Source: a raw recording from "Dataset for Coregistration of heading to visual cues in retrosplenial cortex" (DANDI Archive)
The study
The authors image calcium activity in mouse retrosplenial cortex, in local neurons or incoming axons, while a motor turns a chamber with wall cues around a head-fixed mouse. They ask how this region aligns the sense of heading with visual landmarks.

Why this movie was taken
It is one of many recordings made to compare neural activity with heading relative to the cues; this excerpt was not chosen for its content. Awake female mouse SKKS091 (TITL-GCaMP6s, Slc17a7-Cre) walks with the air-floated floor. One two-photon fluorescence panel shows excitatory cell bodies and neuropil expressing GCaMP6s, brighter when a neuron fires. The chamber is still at 0-3.8 s, then turns at about 19 degrees/s from 3.9 to 53.7 s, returning to its starting heading (-116 degrees) at 22.5 and 41.4 s. Whether the lights were on is not recorded. The 180 frames are about 0.3 s apart, each averaging three raw frames, so faster changes are blurred. Timing assumes 10 raw frames/s; the file's rate field says about 20. Pixels are 1.82 µm (2x2 binned, lightly smoothed), the field about 690 µm wide. Contrast is fixed; motion and bleaching are uncorrected; orientation may be rotated or mirrored.

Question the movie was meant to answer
Does fluorescence of individual cells or neuropil vary with chamber motion or heading, and if so, where and when?

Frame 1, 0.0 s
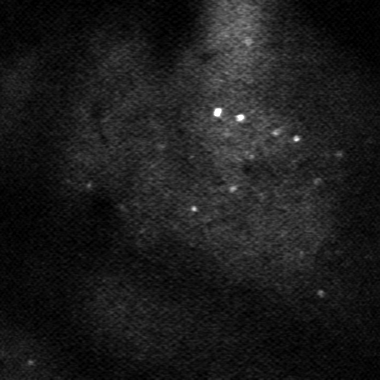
Excitatory neurons of the retrosplenial cortex, which links visual landmarks to the animal's sense of heading, carry GCaMP6s here. When such a neuron fires, calcium enters through voltage-gated channels, binds the sensor and brightens it within a few hundred milliseconds; the signal then fades over a second or more, so bursts register better than single spikes. The diffuse glow between cell bodies is neuropil, the pooled signal of many labelled dendrites and axons. In other recordings from this region, some neurons fire at preferred headings, set by head-direction input and visual cues. Turning the walls around a head-fixed mouse tests whether cells follow the cues, since its head does not rotate and gives little vestibular signal.

The chamber is still. About a dozen compact spots, roughly 10-15 µm across and so the size of cell bodies, stand out from dim neuropil; two neighbours are brightest, with a third nearby. They may be firing, or may simply hold more sensor or more resting calcium; one frame cannot separate these. Most excitatory cells are not resolved, which fits low activity and the sensor's dim resting state. The darker bands and patches are probably blood vessels shadowing the tissue, or uneven expression, rather than silent cortex.

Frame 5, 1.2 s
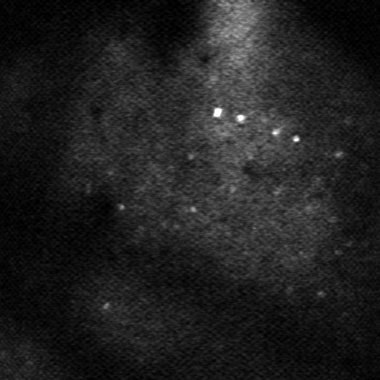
Different excitatory neurons are active from one second to the next although the chamber is still, so this turnover is not driven by wall motion. Several dim cells lose calcium signal: one below the bright pair fades progressively over about 1.2 s, another nearby drops mostly in the first 0.3 s then holds, and an isolated cell near the edge of the field disappears. The slower fades fit calcium being cleared and GCaMP6s releasing it after earlier firing, so some of the first frame's spots were probably transients rather than constantly bright cells. Meanwhile a cell beside a dark patch brightens from about 0.6 s and stays up, a cell in the bright pair's row strengthens gradually, and another, far from the rest, appears at 1.2 s; all have probably just fired.

The brightest pair stays near saturation, which could mean sustained firing or a high sensor load. The neuropil brightens across the whole field by about a fifth over the same 1.2 s. That is what pooled input or shared arousal would produce, although every part of the tissue scales alike, so an optical change with brain movement is also possible. A small focal shift could add to the swapping of dim cells.

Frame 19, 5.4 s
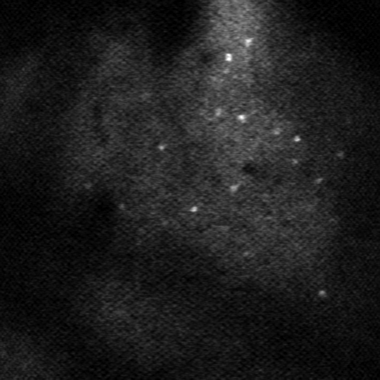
A new set of excitatory neurons becomes active around the start of chamber rotation. Shortly before, at 3.9 s, the field is fairly quiet. By 4.8 s the right-hand cell of the bright pair, which had faded by 2.7 s, has brightened again, along with a neighbour farther along the row, the isolated cell near the vessel-like dark band and one in mid-field. By 5.4 s two cells in the brightest neuropil strip, both inconspicuous earlier, are strong, and two others have risen.

The left cell of the pair instead declines steadily from about 2.7 s, beginning before rotation, as calcium clears after strong firing. Much of that pair's brightness was therefore activity, not fixed sensor load.

Hardly any cell had brightened in the 1.5 s before rotation, so this burst of onsets within about 0.6-1.5 s of the start probably depends on it. It could reflect moving cues or successive headings (about 30 degrees swept so far), but motor-evoked arousal, walking or focal shift could also contribute. One onset cannot separate these. Neuropil rises only a few percent and is already falling by 5.4 s, so the response is mainly sparse and cell-specific.

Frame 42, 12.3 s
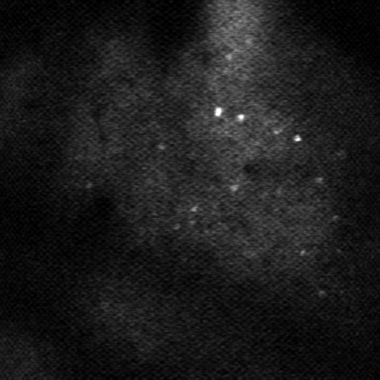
Activity passes from one small set of excitatory neurons to another as the walls sweep on. In the bright neuropil strip, the stronger cell peaks around 6.6-7.8 s, then dims slowly and is faint by 12.3 s; the cell above it also fades. The left cell of the original pair stays dim until 7.8 s but is intensely bright by 9.0 s, a fast rise that fits a burst of spikes. Its right neighbour and the cell farther along the row, both weaker at 6.6 s, strengthen with it. All three stay bright to 12.3 s, probably through continued firing, although slow sensor decay and saturation could prolong the signal.

The order could reflect tuning to successive headings, with the switch about 100 degrees into the turn. But the pair was also bright at the stationary starting heading, which argues against one narrow preferred heading. Shared walking or arousal drive remains possible; repetition near 25 and 28 s would favour heading. Neuropil shows no matching surge.

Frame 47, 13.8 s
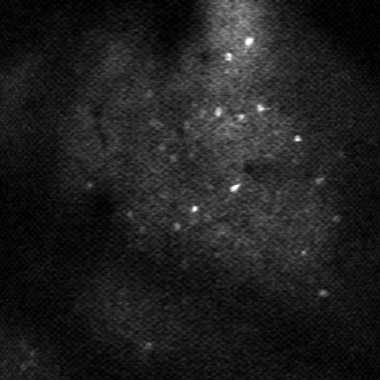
Another set of excitatory neurons switches on as the walls pass roughly half a turn from their starting position. In the bright neuropil strip, the pair active earlier in the turn brightens sharply around 13.2 s, fast enough to suggest new spike bursts. A cell just beyond the original pair follows by 13.5 s, with a short extension that is probably a dendrite. The cell below the dark patch also brightens at 13.5 s, and one farther down by 13.8 s. Meanwhile the left cell of the original pair fades over several frames, as expected if firing slows and calcium is cleared, while the cell farther along its row stays bright.

The recruitment rides on a field-wide brightening of the neuropil, by about a seventh between 12.3 and 13.5 s. A shared drive such as arousal or walking is therefore likely to contribute, though an optical change with brain movement could scale the whole field too.

The strip cells' return about 150 degrees after their first activity argues against one narrow preferred heading; broad or multiple tuning remains possible. A focal shift may contribute: the dark patch's outline changes and several dim cells emerge together. Recurrence near 32 s would favour heading.

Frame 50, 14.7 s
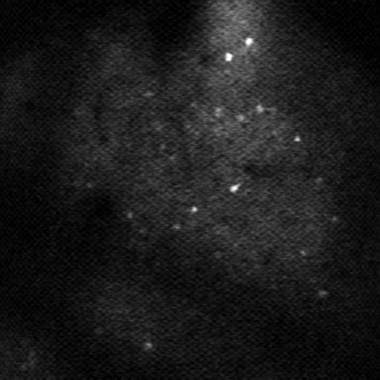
Activity narrows to a few excitatory neurons as the walls turn about another 17 degrees. In the bright neuropil strip, the lower cell jumps in brightness between 13.8 and 14.1 s and holds to 14.7 s, as expected if a further burst of spikes admitted calcium; its upper neighbour stays intense. The cell below the dark patch also stays bright, so these three are probably still firing or retaining calcium from recent bursts.

The original pair instead fades, along with the cell just beyond it, which had brightened only at 13.5 s. That short response suggests a brief burst followed by calcium clearance. The cell farther along the row now begins to dim too.

Several faint cells near the right edge weaken together, and the neuropil across the field loses about a seventh of its brightness by 14.7 s. A shared drive may be ending, or an optical or focal change may be dimming the whole field, but the strip cell's rise runs against it. If heading drives the lower strip cell, it should brighten again near 33 s.

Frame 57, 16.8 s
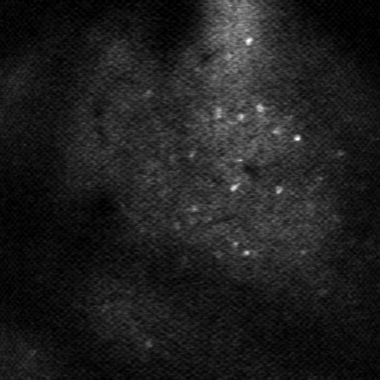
Excitatory activity shifts again as the walls turn another 40 degrees, and the two strip neurons now part ways. The lower one fades steadily from 15.0 s to near background by 16.8 s, a decline over 1-2 s that fits calcium clearance and slow GCaMP6s unbinding once firing stops. Its upper neighbour stays bright, so they probably do not share a single drive.

Meanwhile what is probably the right cell of the original pair and the cell farther along its row brighten again by 15.0 s, so the earlier dimming was only a pause. The row cell stays up while the pair cell eases by 16.8 s. A neuron to the right of the cell below the dark patch rises gradually from 15.0 s, as if building through repeated spikes, and two lower neurons emerge by 16.2 s.

The neuropil across the field brightens by about an eighth between 15.9 and 16.8 s, so a returning shared drive may help recruit the later cells. The dark patch's outline changes again, so focal shift may add to the swapping. If heading drives these recruits, they should return near 34-35 s.

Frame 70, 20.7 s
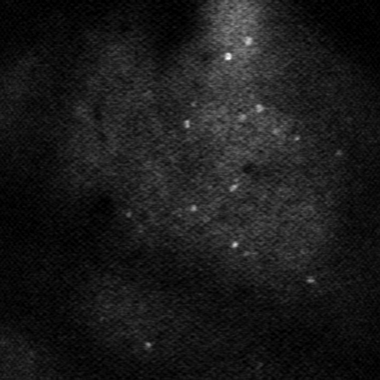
Several excitatory neurons fire in overlapping bouts as the walls turn another 75 degrees, then most quiet together. The lower strip neuron, nearly dark at 16.8 s, rises from 17.4 s to an intense peak around 19.5 s, suggesting a sustained burst, and is fading by 20.7 s. This third response of the turn, about 100 degrees after its 14 s one, weakens the case for a single narrow preferred heading. Its upper neighbour stays bright to about 19 s and then fades, so their activity overlaps without matching.

In the original pair's row, the neuron with a short, probably dendritic process brightens by 17.4 s and holds to 19.5 s, while the cell farther along fades. A neuron to the left of this row and one near the lower right edge of the labelled tissue appear around 17.4-18.0 s, peaking near 18.6-19.5 s.

The tissue shifts sideways by about 5 µm around 18.6 s and then settles, probably as the animal moves. The neuropil is high at 17-18 s and has lost about a fifth by 20.7 s, as many cells dim. Falling arousal or walking drive could cause this, or focal and optical changes accompanying the movement. Heading-driven recruits should return near 37-38 s.

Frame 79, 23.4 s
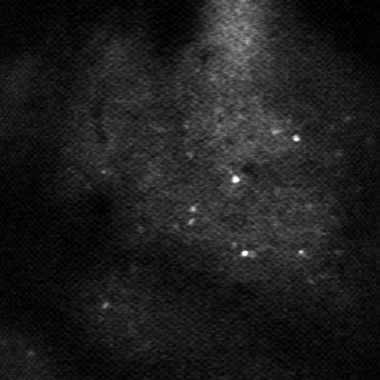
Activity turns over as the chamber returns to its starting heading: the strip neurons and the neuron left of the row lose calcium signal over 1-2 s while a new set fires. A cell beside the dark patch appears abruptly at 21.0 s and becomes intense by 22.8 s, suggesting repeated bursts; the thin process then visible is probably its dendrite. Its lower neighbour fades. Farther down, one neuron ignites from 21.0 s while its neighbour dims. In each case both cells are briefly visible together, so these handovers are not lateral drift, although focal shift remains possible. This rapid recruitment weakens the earlier suggestion of falling arousal.

What are probably the original pair stay faint through 22.5 s, so starting heading alone does not reproduce their first activity. The cell farther along their row does brighten by 23.4 s, roughly matching its rise one turn earlier, at 4.8 s. However, its increase began before the starting heading and it was also active in mid-turn, so this repeat is weak evidence for heading tuning.

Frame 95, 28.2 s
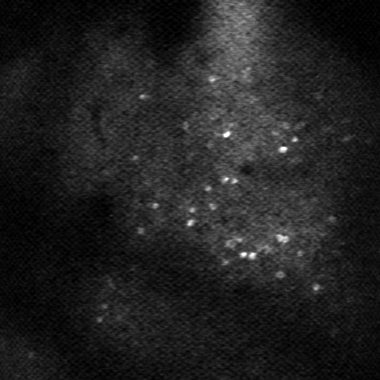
Sparse activity gives way to a near-synchronous appearance of a dozen or more excitatory neurons, about 108 degrees past the starting heading. Until 27.0 s changes are gradual: the neuron beside the dark patch slowly loses calcium signal, one near the end of the original row builds from about 25 s, probably through repeated spikes, and the lower of two neighbours at left strengthens. Between 27.3 and 28.2 s many more brighten, including a neighbour of the dark-patch cell, a strip neuron and a lower cluster. Some appear as rings, as expected for cell bodies whose nucleus excludes the sensor. The neuropil around the lower cluster rises by about a fifth, but much less elsewhere.

So abrupt a shared onset could reflect a common drive, such as a wall cue, locomotion or arousal. However, the fine pattern of the neuropil between the cells changes at the same time, so the imaged plane has probably moved and brought many of these neurons into focus. It falls one turn after the 9 s burst, yet involves different cells. The earlier strip neurons did not return at 25.5-26.7 s; they had faded from about 20-23 s, so they may simply have begun to leave the plane.

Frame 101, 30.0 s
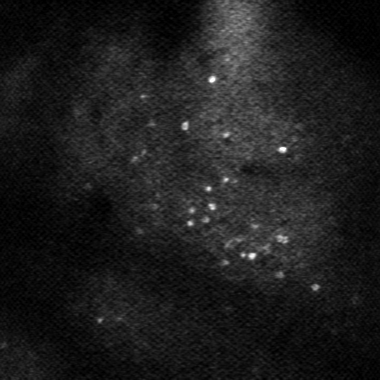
The shared onset at 28.2 s breaks up into separate time courses as the walls turn another 34 degrees, so these excitatory neurons do not share one lasting drive. A neuron at the edge of the bright neuropil strip jumps to intense by 28.5 s and stays there, as does a mid-field cell to a lesser degree, suggesting spike bursts. Others join later: a cell below that one strengthens from 29.1 s, a dim neighbour emerges beside it, and a ring-shaped cell, faint until 29.1 s, builds to 29.7 s, probably through repeated spikes.

Meanwhile a bright cell below the strip fades over about 1.2 s, as expected for calcium clearance after a burst, and one of the lowest bright pair dims while its partner holds.

The neuropil stays high until 29.4 s and then falls by about an eighth at 30.0 s, so a common drive may be ending. Neighbouring cells change in opposite directions, which uniform dimming cannot produce, but a moving focal plane could if they lie at different depths. Heading-driven recruits should return near 47-48 s.

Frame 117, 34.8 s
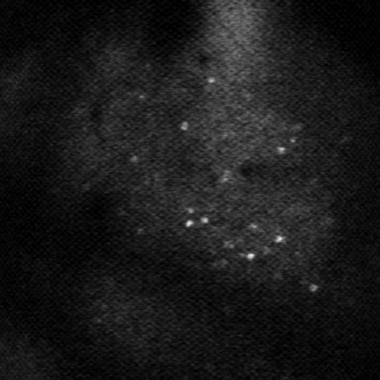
The population that appeared near 28 s thins to a few persistent excitatory neurons as the walls turn another 91 degrees. In the mid-field cluster, two upper cells lose most of their signal by about 31-32 s, as expected when firing stops and calcium clears. A lower, previously dim cell becomes intense at 31.5 s, weakens at 32.4 s, then is strong again from 33.3 to 33.9 s. Its left neighbour stays comparatively steady, but the ring-shaped cell and the strip-edge cell follow the same rise, dip and recovery.

The neuropil pulses with them: it rises near 31.2 s, dips by 32.7 s, rises again at 33.3-33.6 s, then loses about a fifth by 34.5 s as many cells dim together. A field-wide drive that waxes and wanes, such as arousal or walking, could produce this. So could brain movement that alters focus or light collection, which is likely for dips this rapid with so slow a sensor.

Near the lower tissue edge, one cell of a close pair strengthens by 33.3-33.6 s while its partner fades, so not every change is shared. The bright strip shows no strong new burst near 32-33 s, and its edge cell fades, so the predicted one-turn repeats are not seen; if the plane has moved, their absence is weak evidence.

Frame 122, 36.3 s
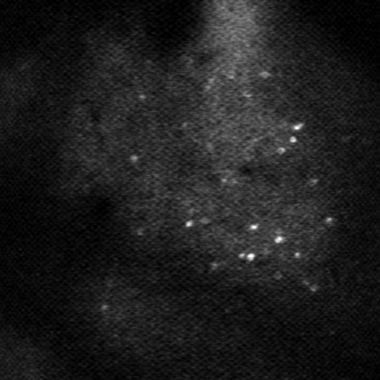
Excitatory firing recovers in a new, partly staggered set of neurons as the walls turn another 28 degrees, so the dimming at 34.8 s was a brief lull. In a row of three to the right of the dark patch, the outermost cell builds from 35.1 s to intense by 36.3 s, probably through repeated spikes. Its elongated shape may include a proximal dendrite. The middle cell stays dim until 36.0 s and then jumps, suggesting a burst, while the innermost slowly eases.

In the close pair near the lower tissue edge, the faded partner regains signal from 35.1 s; a cell above them strengthens sharply by 36.0-36.3 s. Meanwhile, one mid-field cluster cell and a ring-shaped cell above the cluster fade over about 1 s, fitting calcium clearance.

The neuropil also recovers, by about a sixth from 34.8 to 36.3 s, so a returning shared drive or a field-wide optical change may lift the recruits. The fading cells run against that trend, so their quieting is probably their own unless they lie at a depth that is leaving focus. Some lower recruits appear near the predicted one-turn repeat, but uncertain cell identity makes this weak evidence for heading tuning.

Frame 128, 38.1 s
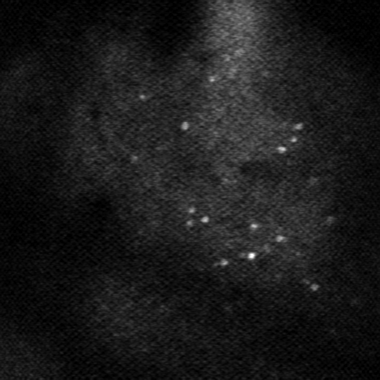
A brief field-wide pulse carries many excitatory neurons up together and then lets them fall as the walls turn another 34 degrees. The neuropil peaks at 36.6-37.2 s, while the tissue shifts a few micrometres, and it loses about a fifth by 38.1 s as most cells dim. Arousal or walking could drive such a pulse, but movement that changes focus or light collection could too.

Within it, firing passes between close neighbours. In the row of three to the right of the dark patch, the innermost cell jumps to intense by 36.9 s, suggesting a burst, while the outer two ease as calcium clears. In the mid-field cluster, one cell fades by 36.9 s and two neighbours brighten by 37.2 s, with all three visible together. A cell beside the bright strip, probably the ring-shaped one that faded earlier, returns by 37.2 s and holds. In the close pair near the lower tissue edge, one cell fades while its partner stays intense. These opposite changes suggest separate drives, although cells at different depths could also trade brightness as focus moves.

A neuron near the lower right edge strengthens roughly when predicted, but it was already visible, and the strip has not repeated its intense burst, so support for heading tuning remains weak.

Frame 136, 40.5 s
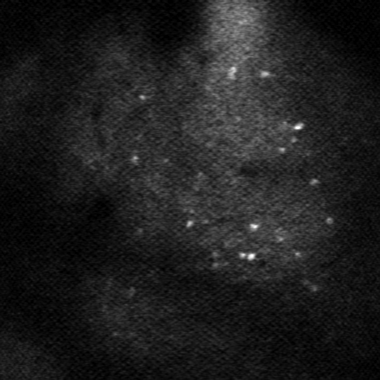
Excitatory firing turns over cell by cell as the walls sweep another 46 degrees toward the starting heading, so the waning at 38.1 s was not a lasting loss of shared drive. The ring-shaped neuron beside the bright strip fades to background by about 39.9 s, as expected when firing stops and calcium clears. In the mid-field cluster, the right cell dims by 38.4 s and the upper one follows more slowly, while the lower-left cell strengthens and holds.

A cell to the right of the strip appears at 39.0 s. One or two adjoining strip neurons build by 40.5 s, probably through repeated spikes. In the row of three, the outermost cell becomes intense by 40.5 s as the innermost declines; in the lower close pair, the faded partner recovers beside its bright neighbour.

The neuropil climbs by about a fifth from 38.4 to 40.5 s, so a shared drive or an optical change may be raising the whole field; the cells that fade against it are probably falling quiet or leaving focus. The building strip neurons lie at least 15-25 µm from the two that fired in the first turn, so they are probably different cells and say nothing about those cells' tuning.

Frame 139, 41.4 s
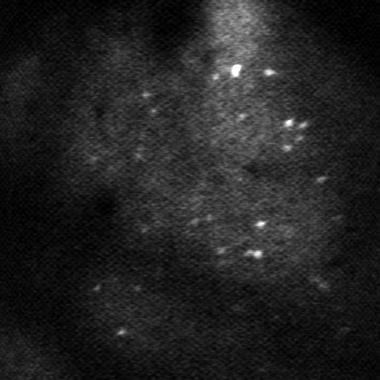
Neurons in the bright neuropil strip fire strongly as the chamber returns to its starting heading. The one or two adjoining cells already building merge into one intense signal by 41.1 s, a climb that fits summed spike bursts, although saturation now hides their separate time courses. The cell to their right strengthens more gradually, and another on the left appears at 41.4 s.

In the row of three to the right of the dark patch, the outermost cell loses calcium signal by 40.8 s. A barely visible neighbour then rises and becomes intense by 41.4 s, while the innermost cell recovers briefly and eases. Far below, an isolated cell emerges from 40.8 s.

The neuropil rises a further tenth to its highest level of the recording, and between 40.5 and 41.4 s the whole labelled field slides by about 9 µm, probably from body and brain movement. Shared arousal or walking drive is therefore plausible, and part of the appearance and fading may be focal. These strip cells are not the ones that were fading at this heading one turn earlier, so their firing neither supports nor opposes heading tuning.

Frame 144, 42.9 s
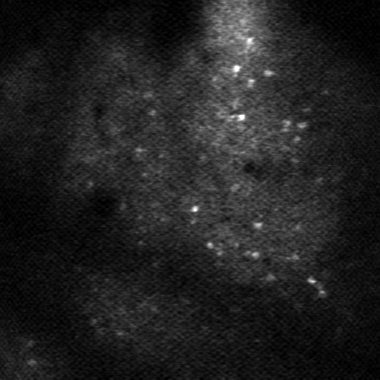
The cells in view change largely because the brain moves as the walls turn 28 degrees past the starting heading. The whole field is displaced by about 13 µm at 42.0 s and settles back to within 2-3 µm by 42.9 s, probably as the animal moves its body. As it settles, several neurons from the first turn reappear at their old positions: the right cell of the original pair below the strip builds from 42.3 s to intense by 42.9 s, with a short side extension that may be a dendrite or a second cell, and a mid-field neuron returns at 42.3-42.6 s. An upper strip neuron re-emerges by 42.9 s, while two cells at the lower right edge brighten in succession.

The merged strip signal stays intense until about 42.6 s, then shrinks, and its right neighbour fades from 42.3 s. In the row to the right of the dark patch, the recently intense cell loses about half its signal between 42.0 and 42.6 s. These declines could be calcium clearance as firing slows, or cells leaving focus.

Several dim cells emerge together as the dark patch's outline changes, so a new focal plane probably explains many of the recruits. The neuropil stays high throughout, so a shared arousal or movement drive may add to it. Heading cannot be judged across such a shift.

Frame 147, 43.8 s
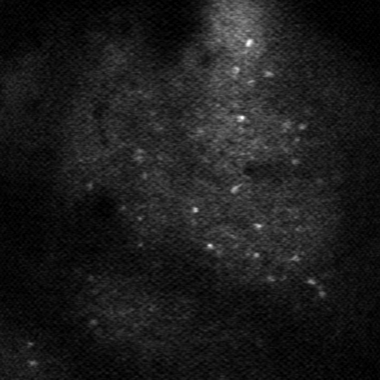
The field settles onto fewer excitatory neurons as the walls turn another 17 degrees, and more cells from the first turn come back. The upper strip neuron brightens by 43.2 s and stays intense, at the same place as the upper strip cell of the first turn, suggesting renewed or continued spiking. The cell just below it loses calcium signal over 0.9 s and is left as a faint ring, its nucleus excluding the sensor; its right-hand neighbour fades too, as expected when firing slows or focus leaves them.

Below the dark patch, the neuron with an oblique, probably dendritic process gains signal gradually from 43.2 s, again where it stood in the first turn. The patch's dark outline widens over the same frames, so returning focus is probably bringing this cell and process into view. Farther up, the right cell of the original pair persists while its side extension disappears, which fits either a dendrite leaving focus or a separate cell falling quiet.

Most other cells dim and the neuropil loses about a seventh between 43.2 and 43.8 s, so waning shared drive or an optical change may contribute. The upper strip neuron was also bright near this heading in the first turn, but its return coincides with the returning plane and the lower strip neuron stays dim, so heading tuning remains unsupported.

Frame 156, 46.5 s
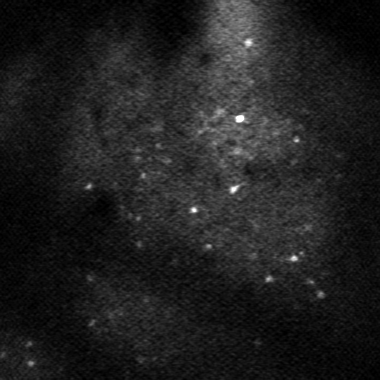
A few excitatory neurons carry most of the activity as the walls turn another 51 degrees, while many recently active cells fall quiet. The right cell of the original pair, below the strip, climbs from 44.4 s to a saturated signal by 45.6 s and holds it, as expected if repeated spikes admit calcium faster than it is cleared. The neuron below the dark patch also gains signal by 45.6 s, with its probable dendrite visible throughout. Firing could explain its rise, but the neuropil pattern is still drifting back toward its first-turn appearance, so improving focus may add to it.

In the strip, the ring-shaped cell disappears by 44.4 s and its right-hand neighbour fades by 45.6 s, fitting calcium clearance or loss of focus, while the upper cell persists. A small neuron on the left brightens by 44.4 s and dims by 46.2 s, probably a brief burst. A lower-right neuron strengthens by 45.6 s as others nearby fade, and the cell farther along the original row returns at 46.2 s.

These opposite changes fit separate drives, but cells at different depths would also part ways as the plane settles. Mass recruitment like that at 28.2 s has not occurred, but its one-turn repeat is due near 47 s.

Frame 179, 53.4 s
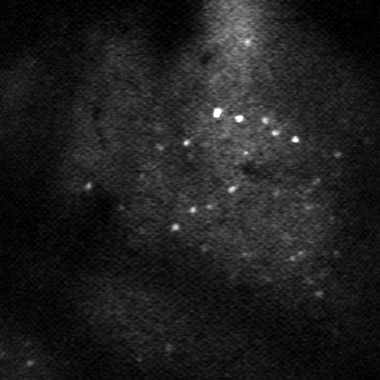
The original constellation below the bright strip fires again, and holds, as the walls turn another 131 degrees. Its right cell stays saturated. Its left cell, faint until 47.4 s, jumps by 47.7 s and is near saturation by 48.6 s, which fits repeated spiking outpacing calcium clearance. Along the same row, the outer cell strengthens by 49.8 s, the middle one builds gradually, and an inner one emerges by 51.0 s. Two neurons farther left and lower gain signal from about 50-51 s.

Meanwhile the lower-right neuron weakens from 48.9 s, and the cell below the dark patch dims slowly by 53.4 s. The neuropil pattern is now steady and its brightness only ripples, so these opposite, staggered changes are better evidence of real firing than those during the earlier plane shifts.

The mass appearance of 28.2 s has not repeated near 47 s, but those cells have probably left the imaged plane, so this says little about heading. The left cell's jump is a weak candidate for a repeat: it comes about 120 degrees past the starting heading, against about 90-100 degrees in the first turn. Yet it was also bright before rotation began, and its new activity outlasts 100 degrees of turning. Locomotion or arousal could sustain it.

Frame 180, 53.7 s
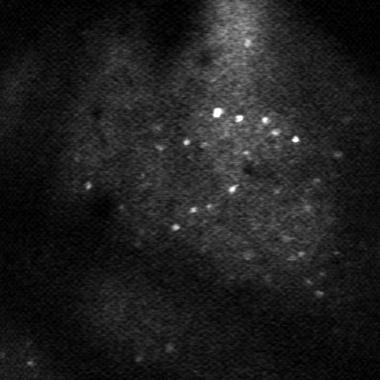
The original constellation below the bright strip is still active as the recording ends, with the walls about 234 degrees past the starting heading. Both saturated neurons of the pair and the outer cell of their row hold their signal, as expected if spiking keeps pace with calcium clearance, although saturation would hide small changes. The row's inner cell gains signal while its middle neighbour stays about level. The neuron below the dark patch also brightens, and its oblique, probably dendritic process is sharper, so its slow decline may have been interrupted by new spikes. However, the patch's outline shrinks and a fine process appears in the strip in the same 0.3 s, so a small focal shift could account for part of both rises.

Neuropil stays steady. At this heading one turn earlier, near 34.8 s, many cells were dimming together, but a largely different set was then in view. Across about 2.6 turns, strong activity has been sparse, the neuropil has risen and fallen repeatedly as a whole, and no heading repeat is convincing; testing weak tuning would need traces corrected for motion in depth, and locomotion data.

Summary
Excitatory retrosplenial neurons brighten when spikes admit calcium that binds GCaMP6s. Only a small minority stand out at any time, and which ones changes within seconds, both with the chamber still (0-3.8 s) and during rotation. Two strip neurons flared near 5-8, 13-15 and 17-20 s. The original pair was bright at 0 s and at 9-12 s, faint at 14.7 s, and bright again by 48-53.7 s. Neuropil brightness also rises and falls across the field, often by about a fifth.

Most cells bright at 0-3 s reappear at the same places after 43 s, while a largely different set fills 28-41 s. The fine neuropil pattern changes in step: it departs gradually from about 20 s, sharply near 27.5 s, and returns from about 42.6 s, just after the brain lurches sideways by about 13 µm at 42.0 s. Comparable recordings keep their pattern. The focal plane therefore probably moved away and came back, so the "mass recruitment" at 28.2 s was probably largely new cells entering focus. Axial shifts of several micrometres are known in awake mice (PMC7318612). Opposite changes in neighbours do not exclude this, because neighbours can lie at different depths.

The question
Partly. Individual cells vary clearly, and neuropil varies as a whole, with peaks near 1.5, 4.5, 13.5, 17.4, 28.5, 33, 37 and 41-43 s. These peaks do not repeat at the same heading. In other cortex, neuropil modulation is coherent over at least 200 µm (PMC5519560), but here every part of the tissue scales alike, so an optical change with movement remains possible.

Chamber motion probably matters at its onset: several cells brighten within about a second of the start, after almost none did in the preceding second, and five other clips from this dataset also show more onsets then than just before. Moving cues, walking and arousal cannot be separated. Other changes preceded rotation.

Heading is unresolved. Cells visible in both the first and third turns do not repeat consistently at matching headings: the upper strip neuron and the cell below the dark patch were bright near the same headings in both, but their return coincides with the returning plane, and the lower strip neuron stayed dim. The focal excursion could have hidden second-turn repeats. The best evidence for real activity is 14.7 versus 53.7 s.

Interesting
1. One constellation of cells disappears and later returns as the brain lurches and the neuropil pattern recovers. This is probably brain movement in depth, perhaps linked to walking or posture; a reactivated ensemble is less likely. Confidence in focal movement: high. Test: match frames to a z-stack, add a calcium-independent marker, and record locomotion.

2. Within the similar-looking plane, strip cells are bright and the original pair faint at 14.7 s; by 53.7 s this has reversed, while the cells below the dark patch remain visible. Subgroups may receive different input, and the persistent cells may fire tonically or carry more sensor. Confidence: moderate for separate activity, low for its cause. Test: motion-corrected traces over many turns, with lights on and off.

3. Neuropil and many cells pulse together, and some pulses (17-19, 37 and 41-43 s) come with tissue shifts. Arousal or walking may drive the cortex, or movement may change focus and light collection. Confidence: high that the field pulses, low for its cause. Test: a second, calcium-independent channel with running speed and pupil size.

